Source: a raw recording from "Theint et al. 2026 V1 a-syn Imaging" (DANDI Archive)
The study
Thy1-jRGECO1a mice were injected in primary visual cortex (V1) with alpha-synuclein pre-formed fibrils, which seed aggregates, or a control solution, then imaged awake through a cranial window over the following months. It asks how cortical alpha-synuclein pathology affects spontaneous and visually evoked neuronal activity.

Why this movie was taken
It is one of many recordings, not picked for what it shows and possibly uneventful. It shows upper-layer V1 of an awake, head-fixed mouse 2 months after injection; the file does not say which injection. Two-photon imaging of jRGECO1a, a red calcium indicator that brightens when neurons and their processes fire; aggregates are not reported. Left: fluorescence. Right: the same field as dF/F against each pixel's 30th percentile in this clip, black 0% to white +82%; faint flickering grain is photon noise. By protocol, gratings drifting in one of 8 directions appeared to the opposite eye for 1 s, with 3 s of gray between; onset times and directions are not in the file. The clip is a 59.6 s excerpt, 150 frames 0.4 s apart, each averaging 4 raw frames (10 Hz), rigidly aligned and smoothed; motion in depth remains, bleaching is uncorrected. Stated pixel size 1.1 µm. The picture may be rotated or mirrored.

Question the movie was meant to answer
Which cells or processes change in calcium signal during grating viewing, when, and how strongly?

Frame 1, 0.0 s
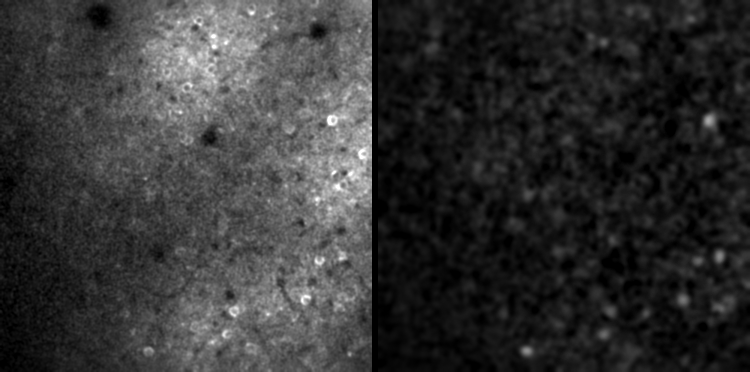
Upper-layer V1 is mostly quiet here, with a sparse set of neurons carrying raised calcium. The labelled cells are probably mainly excitatory pyramidal neurons, as reported for Thy1-jRGECO1a lines [PMC6181368]. Many somata appear as rings because jRGECO1a fills the cytoplasm and is largely kept out of the nucleus, while the haze between them is neuropil, the mesh of dendrites and axons. The larger dark round gaps are probably blood vessels, which carry no indicator.

When a neuron spikes, calcium enters through voltage-gated channels, binds the indicator's calmodulin domain and brightens it; the signal then outlasts the spikes, with a half-decay of about 110–180 ms in V1 of these lines under anesthesia [PMC6181368]. V1 neurons commonly prefer particular grating directions, so each 1 s stimulus should recruit only a subset. The wider study asks whether alpha-synuclein pathology alters this recruitment, though this animal's injection is unknown.

The strongest dF/F spot coincides with a bright ring-shaped soma, and weaker spots match several others among the neurons farther down that same side and one soma near the lower edge. The neuropil lies slightly above baseline across the field. One frame cannot tell whether these cells are starting to fire or recovering from earlier spikes, nor whether a grating is on, so their activity could be visual or spontaneous.

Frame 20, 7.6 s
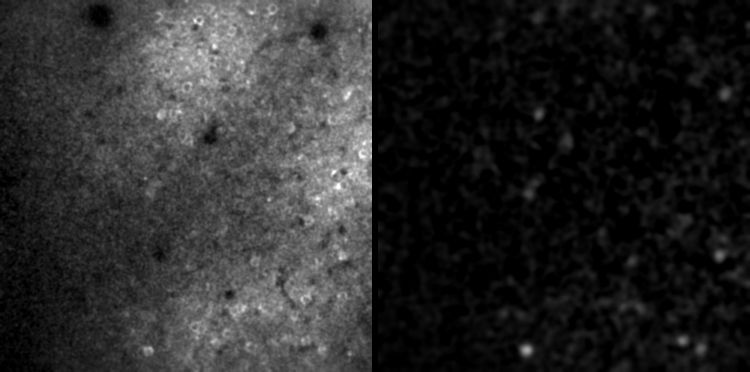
V1 activity passes through a changing, sparse set of neurons, with one abrupt field-wide swing. The soma that was strongest at the start is back near baseline by 1.2 s, when other cells nearby have risen. One soma near the lower side flares at 2.4 s and is gone by 4.0 s; another, higher up, is intense at 6.4 and 6.8 s and only faint at 7.6 s, and a soma at the border of the upper bright patch is equally intense at 6.8 s alone. Such brief transients fit short spike bursts followed by calcium extrusion and indicator unbinding.

Some cells are active again: the soma near the lower edge and one on the more active side are raised at both 0.0 and 7.6 s. Recurrence could reflect a repeated stimulus or spontaneous firing; without onset times, neither is favoured.

The neuropil drops to baseline at 3.2 s and jumps across the field by 3.6 s, its largest rise in this interval, then subsides over the next second or two. Vessels and quiet rings stay in place, so shared synaptic activity is more likely than a shift of the tissue.

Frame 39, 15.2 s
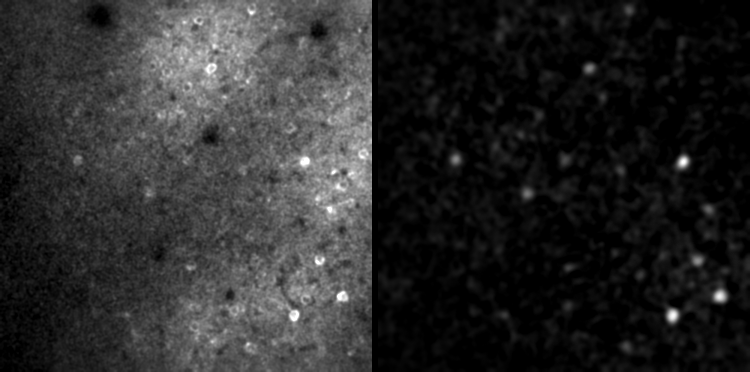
V1 drops into a quiet spell and then recruits a different, strongly firing set of neurons. The neuropil peaks at 8.4 s and is still raised with scattered somata at 8.8 s; two well-separated somata stand out at 10.0 s. At 11.2 and 12.8 s almost everything is at or below baseline, haze included, with only a slight recovery between them at 12.0 s. A field-wide dip like this suggests less shared synaptic drive; vessels and quiet rings keep their places, and bleaching would not recover.

Activity returns at 14.0 s among neurons in the upper bright patch and one soma below the central vessel. By 15.2 s that soma has faded and one patch neuron remains bright, while three neurons on the opposite side fire strongly, two of them already intense at 14.8 s. They do not exceed the brightest somata at 6.8 s. The lower two of these were also modestly raised at 8.8 s, so they may share input.

The active–quiet–active sequence could follow stimulus-and-gray cycles or brain state; without onset times, these cannot be separated.

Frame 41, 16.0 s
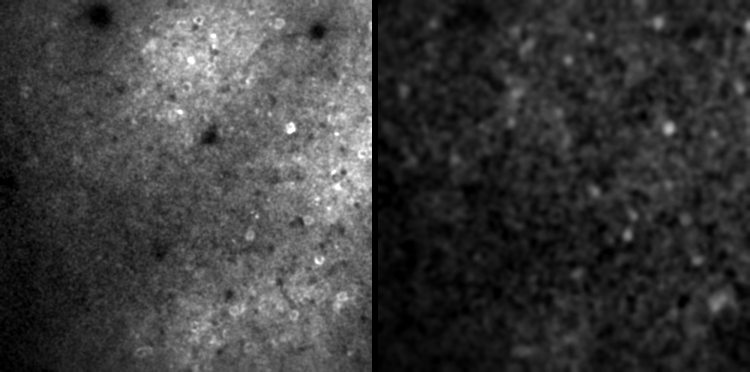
V1 swaps one active set of neurons for another in under a second, and the neuropil then rises with the new set. The three brightest somata fall to faint levels by 15.6 s, as do the active cells on the dimmer side and in the upper patch, leaving the field almost quiet. By 16.0 s the haze is raised across much of the field, most clearly toward the upper and more active side. A soma that had been only a faint ring now gives the strongest signal, joined by weaker somata lower down and in the upper patch.

A joint neuropil rise with scattered somata fits a wave of shared synaptic input that drives only some cells to spike, whether from a grating or from arousal. The vessels, nuclear holes and quiet rings look the same before and after, so a large shift in depth is unlikely, though a very small one could go unnoticed. The drop to about a third in 0.4 s is what this indicator allows once spiking stops, given its reported half-decay of 110–180 ms in V1 of Thy1-jRGECO1a lines [PMC6181368].

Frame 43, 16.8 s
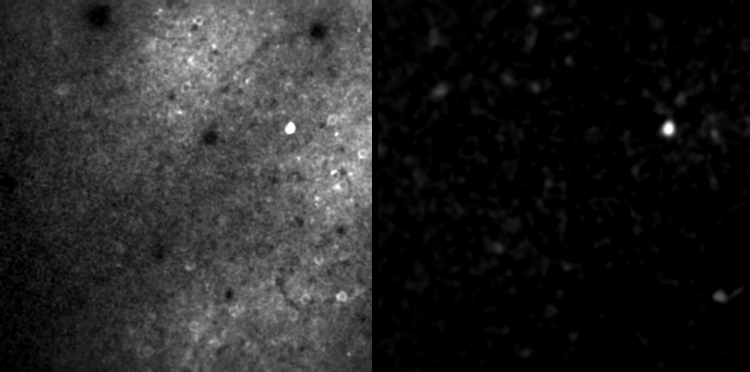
One V1 neuron keeps gaining calcium while activity around it collapses. The soma that led at 16.0 s brightens further by 16.4 s and again by 16.8 s, when it reaches the top of the display range. A climb over 0.8 s fits sustained or repeated spiking, with each calcium load adding before the last is cleared. At 16.4 s it had company: a small soma just below it, a close pair to the side and a few cells lower down. By 16.8 s most are faint or gone, though one lower soma stays raised.

The neuropil weakens only a little by 16.4 s, then falls to near baseline across the field within 0.4 s. Withdrawal of shared synaptic input explains this simply, because this indicator unbinds fast enough to follow it. The vessels and the rings of inactive cells stay where they were, so a depth shift is not needed. The leading neuron therefore probably goes on spiking after the shared drive has ended, rather than merely reporting it.

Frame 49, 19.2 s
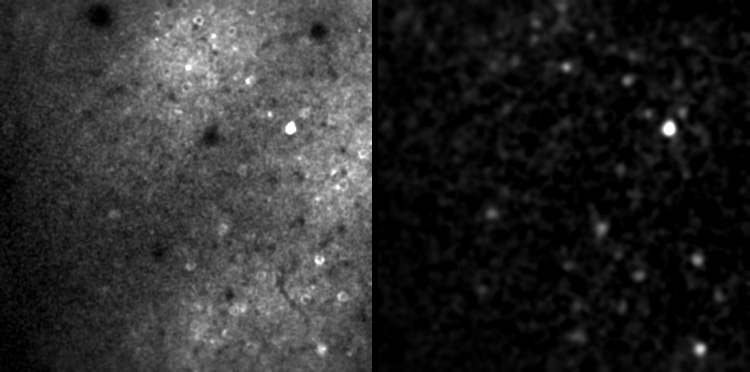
V1 recruits a fresh cluster of neurons, and the leading neuron goes through a second bout. Its signal falls by about half or more between 16.8 and 17.2 s, stays weak through 18.0 s, then jumps at 18.4 s and gains to its strongest level at 19.2 s. My sustained-firing reading at 16.8 s should therefore become repeated bouts; the tissue around it stays in the same focal plane throughout. The two rises start about 2.4 s apart, less than the 4 s grating cycle, so they cannot both be onset responses at the same delay.

As the neuropil recovers from 17.6 s, somata around the leader rise; one close neighbour peaks at 18.4 s and fades while the leader still gains, so they do not simply fire together. The lower soma faintly active at 16.8 s stays bright from 17.2 to 18.8 s, probably through continued spiking, and fades by 19.2 s as a soma farther down appears. Shared input with cell-specific timing could explain this.

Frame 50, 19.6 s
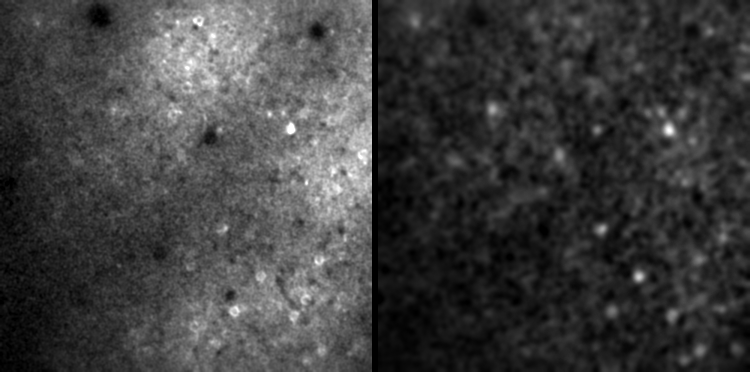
V1's most active neuron loses part of its calcium signal in 0.4 s, while the neuropil rises across most of the field. The neuron is still clearly raised, and a drop of this size is within the reach of jRGECO1a unbinding if its spiking slows. Two somata in the upper patch and one near the lower edge fade in the same step. A lower soma brightens, two appear on the dimmer side, and several sharper rings and small spots emerge lower down and beyond the central vessel.

Opposite changes in somata and haze could mean that fresh shared input reaches many dendrites and axons as one spiking bout ends. Here a small shift in depth probably contributes too, because structures not seen in the preceding second come into view. The leader's earlier peaks at 16.8 and 19.2 s came without such a change, so its repeated bouts stand. The soma left of the lower group stays raised in both frames, making its activity more credible.

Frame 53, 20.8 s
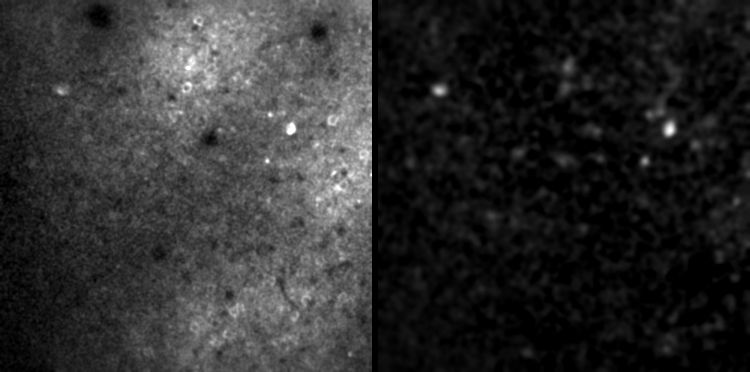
V1 runs through a short active spell, with raised neuropil and scattered somata, that ends almost everywhere by 20.8 s. At 20.0 s new somata stand out beside the central vessel, on the dimmer side and along the more active edge. Several persist to 20.4 s, and one near that edge strengthens, so real firing is plausible for these; a compact spot that flares at 20.0 s is less credible. By 20.8 s nearly all have faded with the haze, as calcium clearance would allow in 0.4 s.

The leading neuron does the reverse: it falls to a broad dim ring while the neuropil is high, then returns as a solid bright body as the haze collapses. The change from filled body to broad ring, together with spots and rings that are new around it, suggests that the focal plane shifted slightly between 19.6 and 20.4 s and then came back. This dip is therefore not good evidence that the neuron fell silent. Its peaks at 16.8 and 19.2 s came in the usual plane, so repeated bouts still hold.

On the dimmer side, a soma raised modestly at 20.4 s becomes strong by 20.8 s, most simply through spiking.

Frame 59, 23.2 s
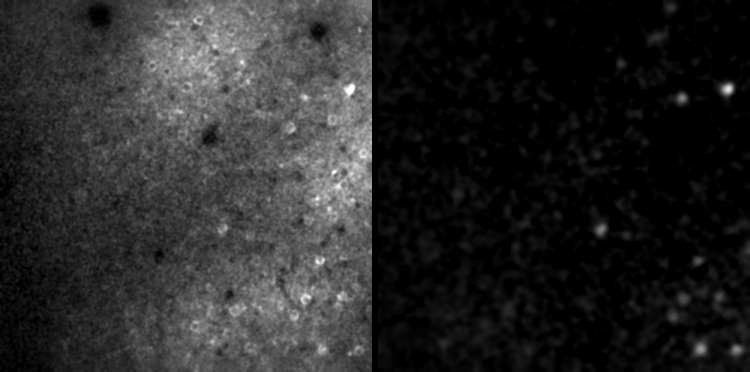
V1 now shows staggered firing in single neurons, with the tissue steady in the focal plane. The leading neuron peaks at 21.2 s, then fades stepwise to a dim ring by 23.2 s. A smooth decline over more than a second, much slower than the indicator's own decay, fits spiking that tapers off rather than stopping at once.

As it fades, other cells take over one by one while the neuropil stays low. A soma above it appears at 22.0 s, peaks at 22.4 s and weakens. A neuron lower on the more active side brightens from 21.6 to 22.4 s, holds, then drops by 23.2 s. The soma near the edge dips at 22.0 s and then climbs to become the strongest. Several lower somata join from 22.8 s.

One shift in depth should not produce such staggered courses. Cell-specific inputs could, whether grating-driven or spontaneous.

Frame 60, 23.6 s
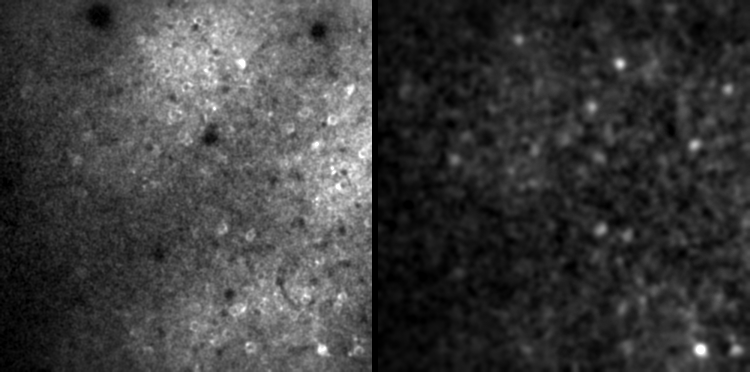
V1 switches from a low-neuropil state with a few active neurons to a broad neuropil rise with a largely different set. Somata in and below the upper patch brighten, as does one toward the more active edge, and a weaker one appears on the dimmer side. The edge soma that led at 23.2 s falls to a modest level, its neighbour disappears into the haze, and several lower somata fade.

A wave of shared synaptic input could raise calcium in many dendrites and axons while pushing only some cells to spike. Vessels, nuclear holes and the rings of inactive cells match before and after, so this change of active set is unlikely to come from a large shift in depth. The rise comes about 4 s after the one near 20 s, which suits the grating cycle, though two intervals cannot establish a rhythm.

The best candidates for real firing are cells active in both frames. The soma near the lower edge strengthens to become the brightest, consistent with further spiking, while its side neighbour and the soma below the central vessel stay raised. Cells that are new here need to persist before their firing is secure.

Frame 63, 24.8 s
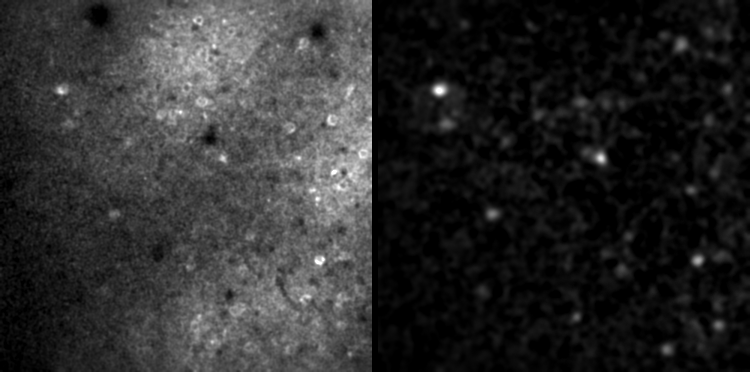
V1 activity passes to new neurons while the neuropil raised at 23.6 s persists to 24.4 s and then falls sharply in the last 0.4 s. The clearest event is in a soma toward the more active edge: it is only a ring at 23.6 s, flares strongly at 24.0 and 24.4 s, then returns to the same ring. The ring is visible before and after, and the final drop is within reach of this indicator's fast unbinding, so a brief spike burst is the simplest account.

Below the central vessel, two adjacent somata diverge: one fades at 24.0 s as its neighbour brightens through 24.4 s and then falls away. Closer to the vessel, another soma climbs through 24.4 to 24.8 s, probably through continued spiking. A dimmer-side soma jumps from modest to strongest at 24.8 s as the haze collapses. The same soma was bright at 20.8 s, 4 s earlier and in the same phase, so it may fire as shared activity ends, perhaps at grating offset.

The lower-edge soma falls by more than half by 24.0 s but stays raised, consistent with spiking that slowed after 23.6 s.

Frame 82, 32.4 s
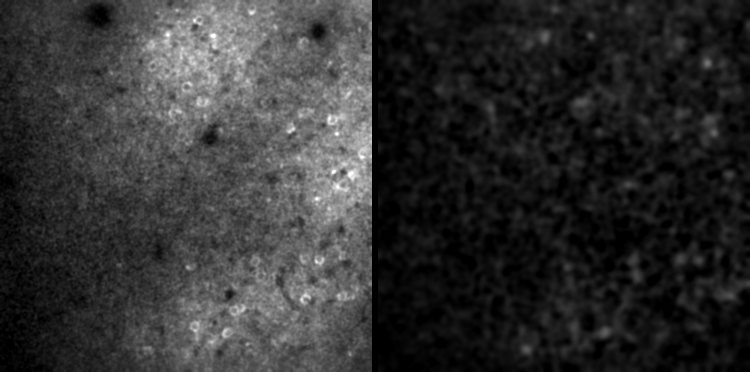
V1 passes from strong firing in a few neurons into another field-wide quiet spell, then partly recovers. By 26.0 s the cells leading at 24.8 s have faded, and two others are intense: one at the lower border of the upper patch, the other beyond the central vessel toward the more active side. Both are gone by 27.2 s, consistent with brief spike bursts.

The neuropil rises modestly to 28.0 s, 4 s after the previous rise, and drops by 28.4 s. At 28.8 and 30.0 s it sits at or below baseline, as at 11.2 and 12.8 s. Many rings stay visible, so loss of focus alone is an unlikely cause; reduced shared synaptic drive is plausible, but neither brain state nor gray screen can be confirmed.

The haze rises by 31.2 s with a small group of neurons on the more active side. One keeps its ring before, during and after brightening, and a lower neuron, faintly raised through the quiet, strengthens; these are credible firing. By 32.4 s both have faded while the neuropil stays raised, so shared activity can outlast strong somatic signals.

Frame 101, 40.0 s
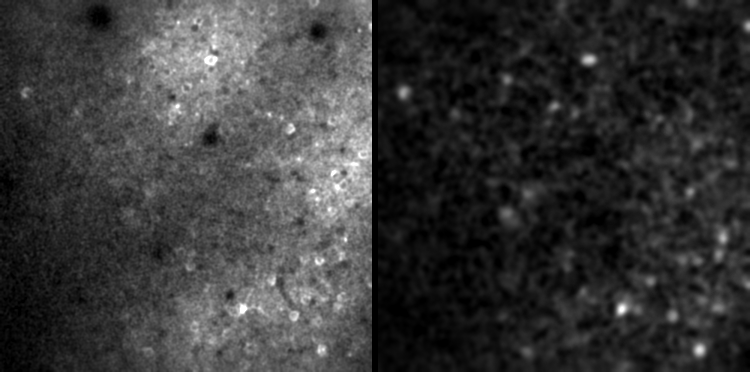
V1's neuropil now follows a clear rhythm of about 4 s, the length of the grating cycle. It is raised at 32.4, 35.6–36.4 and 40.0 s and low at 33.6 and 37.6 s. Earlier rises at 3.6, 8.4, 16, 20, 24 and 28 s fall on the same timing, with only a weak one at 12 s; the quiets at 12.8 and 28.8 s fall in the expected low phase. Grating-driven input is plausible, since V1 neuropil is known to respond reliably to gratings [PMC5519560], but onset times are missing.

The clearest firing is in the soma beyond the central vessel that led at 19.2 s. It is a ring at 32.4 s, fires briefly at 32.8 s, then climbs again to fill intensely at 34.8 and 35.2 s and is a ring by 36.0 s, as two spike bursts would produce. A lower soma on that side is strongest at 35.2–35.6 s, quiet at 37.6 s and strong again at 39.2 s, so it probably fired twice.

By 40.0 s a different, scattered set dominates: a soma in the upper patch, one on the dimmer side and two low down, while several lower cells fade.

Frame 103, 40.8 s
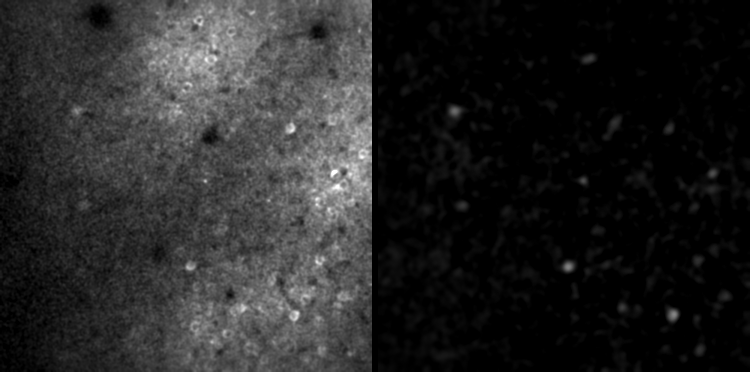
V1's shared activity collapses while a few neurons outlast it. One lower soma gives the clearest firing: a modestly raised ring at 40.0 s, it fills intensely at 40.4 s and is a ring again by 40.8 s, still raised, as a brief spike burst followed by calcium clearance would produce. The upper-patch soma and two low ones stay bright through 40.4 s, so their activity is credible, then fade as the neuropil drops within 0.4 s.

The same sudden drop ended at 16.8, 20.8 and 24.8 s, all multiples of 4 s apart. This strengthens the grating-cycle reading. The fall is not too fast for calcium clearance, given the short half-decay reported for this indicator in Thy1 lines [PMC6181368]. Light from the screen is unlikely to explain it, because the vessels barely brighten when the tissue does. Running, whisking or arousal timed to the stimulus remains possible.

By 40.8 s a soma well below the central vessel brightens from a faint ring, and one on the dimmer side, already raised at 40.4 s, is still visible; both could be late firing.

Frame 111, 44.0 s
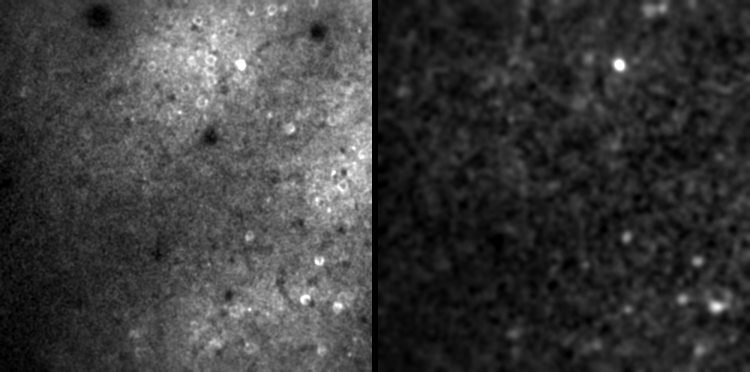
V1 goes almost silent and then enters another shared active phase, led by a few strongly firing neurons. Scattered cells still show calcium at 41.2 s, including one beside the central vessel. At 41.6 s the neuropil rises briefly and an upper-patch soma fires intensely with a few others; by 42.0 s this set has weakened. By 42.4 and 42.8 s somata and neuropil are both near baseline. By 43.6 s the haze has risen across the field.

A soma at the edge of the upper patch brightens with it and fills intensely by 44.0 s, probably through continued spiking. A lower soma and one beyond the central vessel are rings at 42.8 s, fill by 43.6 s and weaken by 44.0 s, as brief bursts would.

High neuropil at 44.0 s again fits the 4 s cycle, while the smaller rise at 41.6 s falls outside it, so some shared activity is probably spontaneous. The dimmer-side soma is gone by 41.2 s, as a short burst would be.

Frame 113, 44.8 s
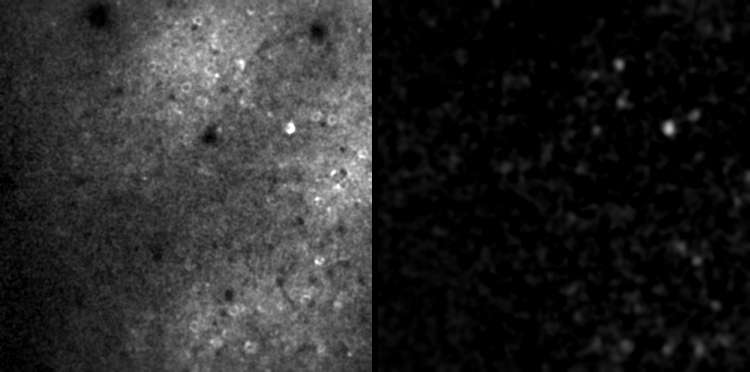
V1's shared activity ends again, and strong calcium signal passes from one neuron to another. The soma at the edge of the upper patch stays intense through 44.4 s, supporting continued spiking, then drops to a modest level by 44.8 s. Most of the lower group is already fading at 44.4 s, but one ring there stays raised throughout, so its activity is credible.

The neuropil falls by about half at 44.4 s and nearly to baseline by 44.8 s, again in step with the drops at 16.8, 20.8, 24.8 and 40.8 s. This strengthens the case for a 4 s rhythm. Withdrawal of grating-driven input and behaviour timed to the stimulus both remain possible.

As the haze falls, the soma beyond the central vessel turns from a ring near baseline into a filled body. Late spiking is the simpler reading, because its ring was visible beforehand and the vessels and quiet rings around it do not change. It fires here as its neighbours go quiet, so it must receive some input of its own. A signal that persists or decays gradually would favour firing further.

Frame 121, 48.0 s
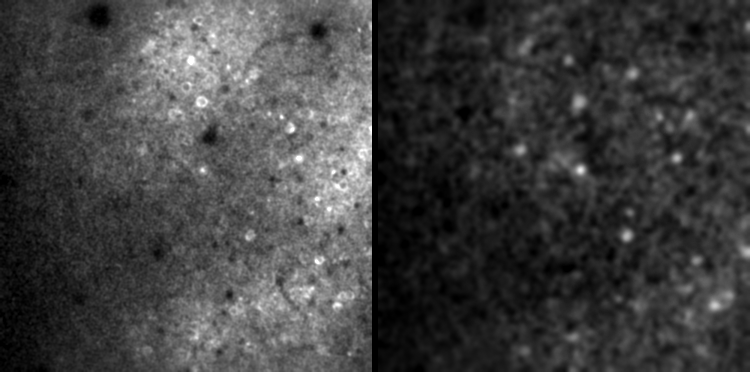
V1 stays in its low-neuropil phase for about 2 s, then recruits neurons one by one before shared activity returns. The soma beyond the central vessel passes my test: it stays filled and bright from 44.8 through 47.2 s, which fits sustained spiking. The haze stays low for most of that time, so its drive is not the shared one. It weakens by 47.6 s, just as the haze rises.

Some cells start before the haze. The soma below the central vessel is faint at 46.0 s and climbs to 48.0 s, probably through continued spiking. A lower soma begins faintly at 46.4 s, becomes intense by 47.2–47.6 s and drops by 48.0 s, as a brief burst would. Such staggered courses suggest cell-specific input.

The neuropil rise at 47.6 s comes 4 s after the one at 43.6 s, fitting the rhythm without identifying its cause. New somata at 48.0 s, including two in the upper patch, still need to persist.

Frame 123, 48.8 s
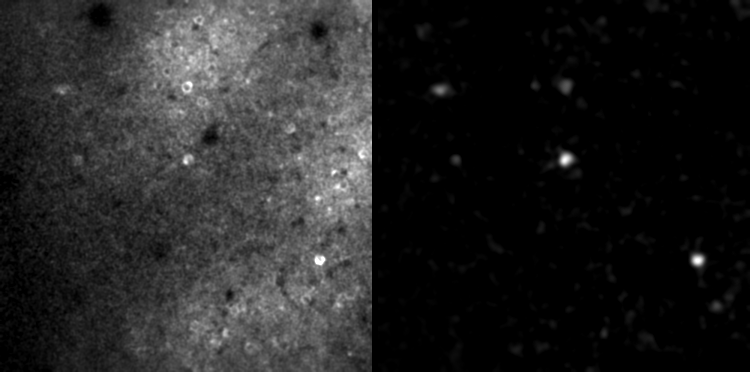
V1's shared activity closes again while strong calcium signal passes to two other neurons. The neuropil halves at 48.4 s and collapses by 48.8 s, the same two-step fall seen 4 s earlier, which supports the rhythm without separating grating-driven input from behaviour timed to the stimulus.

The clearest firing is in a lower soma that is a modestly raised ring at 48.0 and 48.4 s, then fills intensely by 48.8 s, as a spike burst would produce. A close pair farther down brightens through 48.4 s as the haze is already falling, then fades, so cell-specific input is plausible there.

A soma beside the one below the central vessel appears abruptly at 48.8 s, with two fainter ones on the dimmer side. The upper of these two is the same neuron that was raised at 16.8 s and bright at 20.8 and 24.8 s, each time as the neuropil collapsed. It may prefer the end of the shared phase, such as grating offset; the tissue shows no matching shift in depth.

The climbing soma of 48.0 s falls to about a third in 0.4 s, as expected if its spiking stops; the new upper-patch pair also fades.

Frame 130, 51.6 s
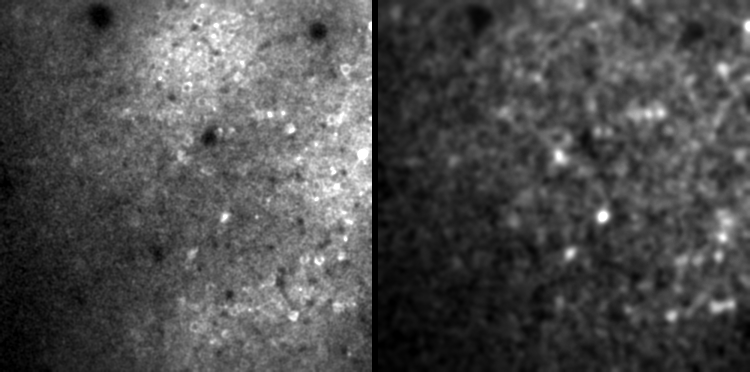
V1's lower soma outlasts the collapse, and the strongest neuropil rise so far then arrives with visible tissue movement. That soma is bright at 48.8 s, weaker at 49.6 s and strong again from 50.4 to 51.2 s in the same place, so renewed spiking is plausible. A soma beyond the central vessel appears at 49.6 s, fills by 50.4 s and declines, as a burst would produce. The soma below the vessel and the dimmer-side cells fade by 49.6 s.

The neuropil climbs at 51.2 s and surges at 51.6 s, 4 s after the 47.6 s rise. The tissue is stretched and blurred at 50.8 and 51.2 s. At 51.6 s it is sharp again but shows spots and rings that were not in view before, several of which also appeared near 20.0 s, so the focal plane has probably shifted in depth. The mouse may therefore have moved; locomotion and arousal are known to raise V1 activity, but new somata here are unreliable.

Uniform screen light should raise dF/F most in dim tissue and vessels, which instead change least, weakening that explanation.

